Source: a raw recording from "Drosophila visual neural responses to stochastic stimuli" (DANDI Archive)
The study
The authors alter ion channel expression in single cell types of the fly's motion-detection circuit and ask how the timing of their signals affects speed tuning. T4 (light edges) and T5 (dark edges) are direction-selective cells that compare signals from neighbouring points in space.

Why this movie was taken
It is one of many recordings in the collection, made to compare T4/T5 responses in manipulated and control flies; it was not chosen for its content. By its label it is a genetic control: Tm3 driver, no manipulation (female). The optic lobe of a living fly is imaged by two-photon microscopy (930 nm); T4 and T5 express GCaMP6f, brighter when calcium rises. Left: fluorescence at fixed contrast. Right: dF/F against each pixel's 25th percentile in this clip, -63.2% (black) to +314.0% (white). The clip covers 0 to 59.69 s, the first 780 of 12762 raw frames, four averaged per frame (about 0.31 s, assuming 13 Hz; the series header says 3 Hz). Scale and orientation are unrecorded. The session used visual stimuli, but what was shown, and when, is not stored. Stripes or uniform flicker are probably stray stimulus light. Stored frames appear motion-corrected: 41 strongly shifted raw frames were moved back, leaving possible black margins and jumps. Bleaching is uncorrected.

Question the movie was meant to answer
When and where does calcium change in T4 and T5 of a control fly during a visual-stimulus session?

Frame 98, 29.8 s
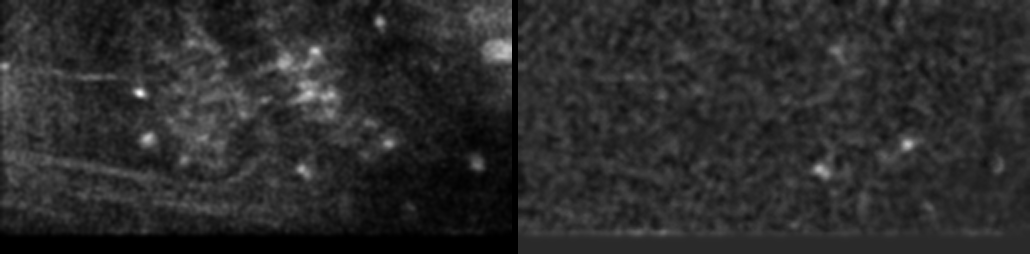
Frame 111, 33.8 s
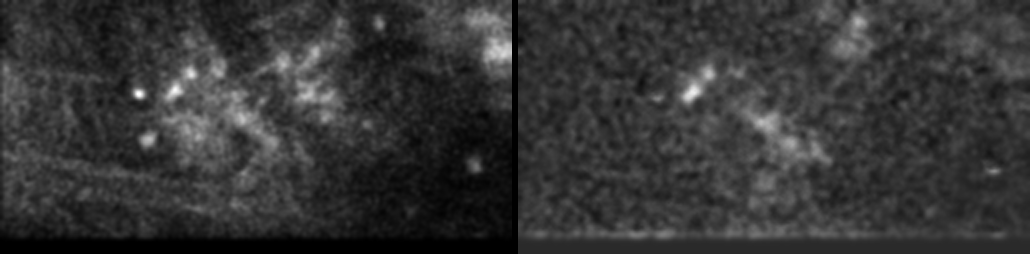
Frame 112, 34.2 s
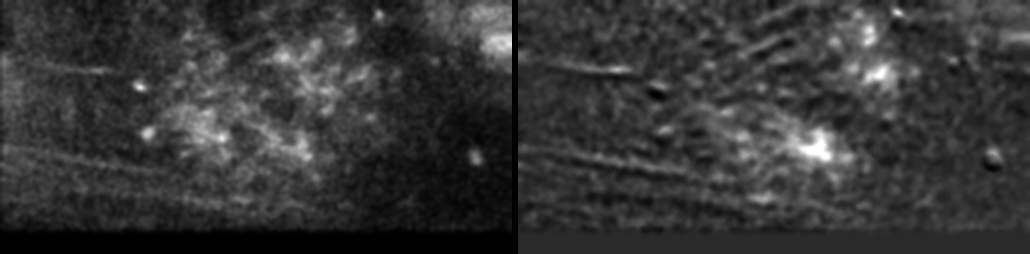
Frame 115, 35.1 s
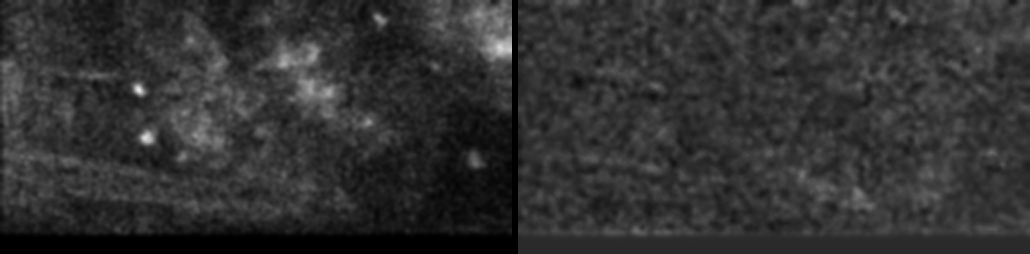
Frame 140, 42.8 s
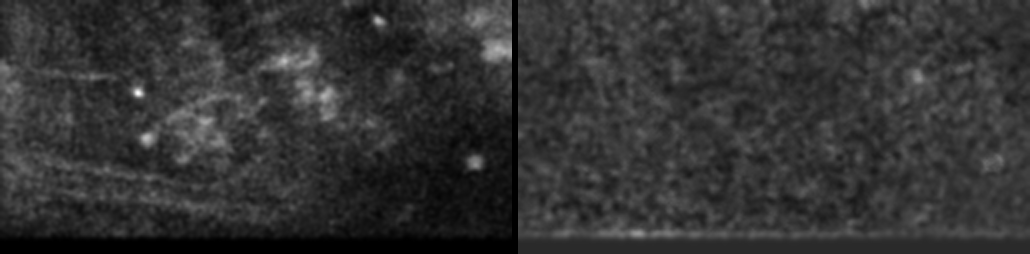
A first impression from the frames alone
One swelling stays bright for seconds in both dark intervals and not in the bright interval between them. Seen: a compact spot is faint at 27.1 s, strong from 28.9 to 30.5 s and weaker at 32.3 s, while the background glow is low and steady. It is absent on the sheets from 33.8 to 45.8 s, when the glow is rising or high. It returns, weaker, in almost the same place at 50.5-54.5 s, after the second fall in glow. The notes treated 28-32 s as possibly spontaneous and missed this return. Known: T4/T5 mainly signal moving edges, so seconds of calcium under an unchanging screen are not expected from motion tuning alone. Inference: one neurite may have a sustained darkness or post-dark-edge signal, or slow calcium clearance. Against this, it is not clear in the dark first 9 s, when settling and misalignment were strong. The return is weak, and slow focal drift brightened other spots late in the movie.

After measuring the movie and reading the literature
One nerve swelling glows seconds after screen darkening
In one living control fly, a single small swelling in the motion-detecting region brightened for about six seconds in one dark period and more weakly in the next, but not in the first of the three dark periods, so darkness alone does not explain it and two events cannot show what does.

The boldest claim that survives is small: one profile in one fly brightened in 2 of 3 dark intervals, once for about six seconds and once more weakly, and in neither bright interval. It also brightened during the last glow rise. A link to low light is not established: rotating its trace against the glow gives p = 0.097. The deciding test, averaging over the whole recording with stimulus times, could not be run.

After re-registration and local ring subtraction, the profile rests at about 113 units. It rises at 26.8 s, holds a plateau about 460 above rest with no decay, and falls between 32.0 and 33.5 s, mostly before the glow rises. A weaker elevation in the same place is clear at 50.2-53.2 s. Both are present without my registration and in the dF/F panel. Focus does not explain the first: structure elsewhere is unchanged around it, and isolated bodies do not follow it. The second is less secure because of slow focal drift.

Against a tonic darkness signal, the first dark interval shows no rise, the second event fades while glow is still low, and the spot brightens at 59 s as glow increases. Neighbours keep different schedules: one fires during a glow rise and again at 28-31 s. In this movie 7 of 8 local events lasting at least 3 s start between 24.6 and 31.4 s, and none in the second dark interval. That suggests a single episode as much as a repeated light response.

The glow recurs on a similar schedule in other flies, so it is probably programmed, but what was shown is unknown and an edge may still have been moving where light did not leak. The best reading, at about 42%, is a variable T4/T5 response to the light-to-dark transition; spontaneous or state-related activity is close behind at about 38%. One profile in the Mi4-TNT fly follows both falls and decays over four to six seconds, a relative and not a replicate. No other movie shows the plateau: 0 of 5.

The excerpt itself, with two falls in 60 s, could have produced the apparent repetition. Averaging could merge brief events but not create a six-second one.

The source paper could not be opened. The nearest opened paper reports that control T4/T5 hardly respond to full-field flashes; Tm9, a T5 input, gives sustained OFF responses. Brightness over time is seen; calcium, cell type and cause are untested.

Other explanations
1. Spontaneous or state-related activity, only loosely tied to the screen (about 38%). FOR: neighbours switch on together about 27.7 s but not in dark 2; 7 of 8 long events fall in one 7 s stretch; (303,170) also fires during a glow rise; third rise at 59 s; p = 0.097. AGAINST: both main events follow falls.
2. Tonic darkness signal (about 8%). FOR: 5 s flat plateau. AGAINST: nothing in dark 0; dark 2 fades while glow stays low; rise during increasing glow.
3. Slow calcium clearance after one brief response (about 4% for event 1; possible for event 2). AGAINST for event 1: slope +17/s, drop within about 1.5 s. The rec_15982740 profile does look like slow decay.
4. Focus, drift, registration or display artefact (about 6% for event 1, about 15% for event 2). FOR: slow focal drift brightened other bodies late. AGAINST: present without re-registration and in both panels; similarity 0.96-0.97 around event 1; stable bodies do not follow it.
5. Stray light (about 1%): broad, removed by the ring, opposite in sign.
Projection, averaging, excerpting: a single plane is imaged, so a neighbouring cell just out of plane could contribute. Four-frame averaging (0.31 s) and 1 px smoothing cannot make a 6 s event, but could merge rapid brief events into a plateau. The excerpt matters most: 60 s of a roughly 16 min recording gives two falls, so 'in both dark intervals' may be chance.

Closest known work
NEAREST: PMC13211874 (opened, passages): GCaMP6f in T4/T5 terminals; control T4 and T5 hardly respond to full-field ON or OFF flashes; blocking C2/C3 reveals T4 ON responses, slower with C3. Same: cells, indicator, question of non-motion responses. Differs: population averages, full-field flashes, and no plateau in a single profile under low light in the passages read. What is left as new: at most a seconds-long, inconsistent elevation of one profile after a light-to-dark transition in one control fly.
PMC8371135 (opened, passages): Tm9, an input to T5, answers full-field OFF flashes with sustained kinetics and tracks T5 tuning. Same: a possible source of sustained OFF drive. Differs: the sustained flash response is in Tm9, with 2 s flashes.
PMC6917495 (opened, passages): whole-cell T5 recordings show plateau-like depolarisation to longer static dark bars on the leading side (flashes up to 160 ms). Same: static OFF stimuli can hold T5 depolarised. Differs: voltage, a far shorter scale.
PMC8967382 (not opened, title and abstract opening): luminance and contrast signals of first-order interneurons; a lead for luminance drive only.

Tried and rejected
Focus excursion (plane similarity), stray light (ring subtraction), misregistration (peak fixed within 1-2 px; also present without re-registration), slow clearance in event 1 (plateau slope). A field-wide population of dark-sustained profiles: no clear excess over shifted labels. Circular-shift p values near 0 for spot against glow were not relied on: shifts were drawn from about two cycles, the same test calls (303,170) and (366,154) significant although neither is raised in dark 2, and a binary full-clip rotation gives p = 0.097. High-frequency covariation of spot and neighbour (r = 0.78) was not taken as one cell, since spot and the round body also covary (r = 0.53, 15 frames). Bootstrap intervals describe variation within these intervals, not across presentations. The census phase boundaries and thresholds in a check were chosen after seeing the movie. The rec_15982740 site (119,21) is noisy and was not counted. If the header's 3 Hz were true, durations would be about four times longer.

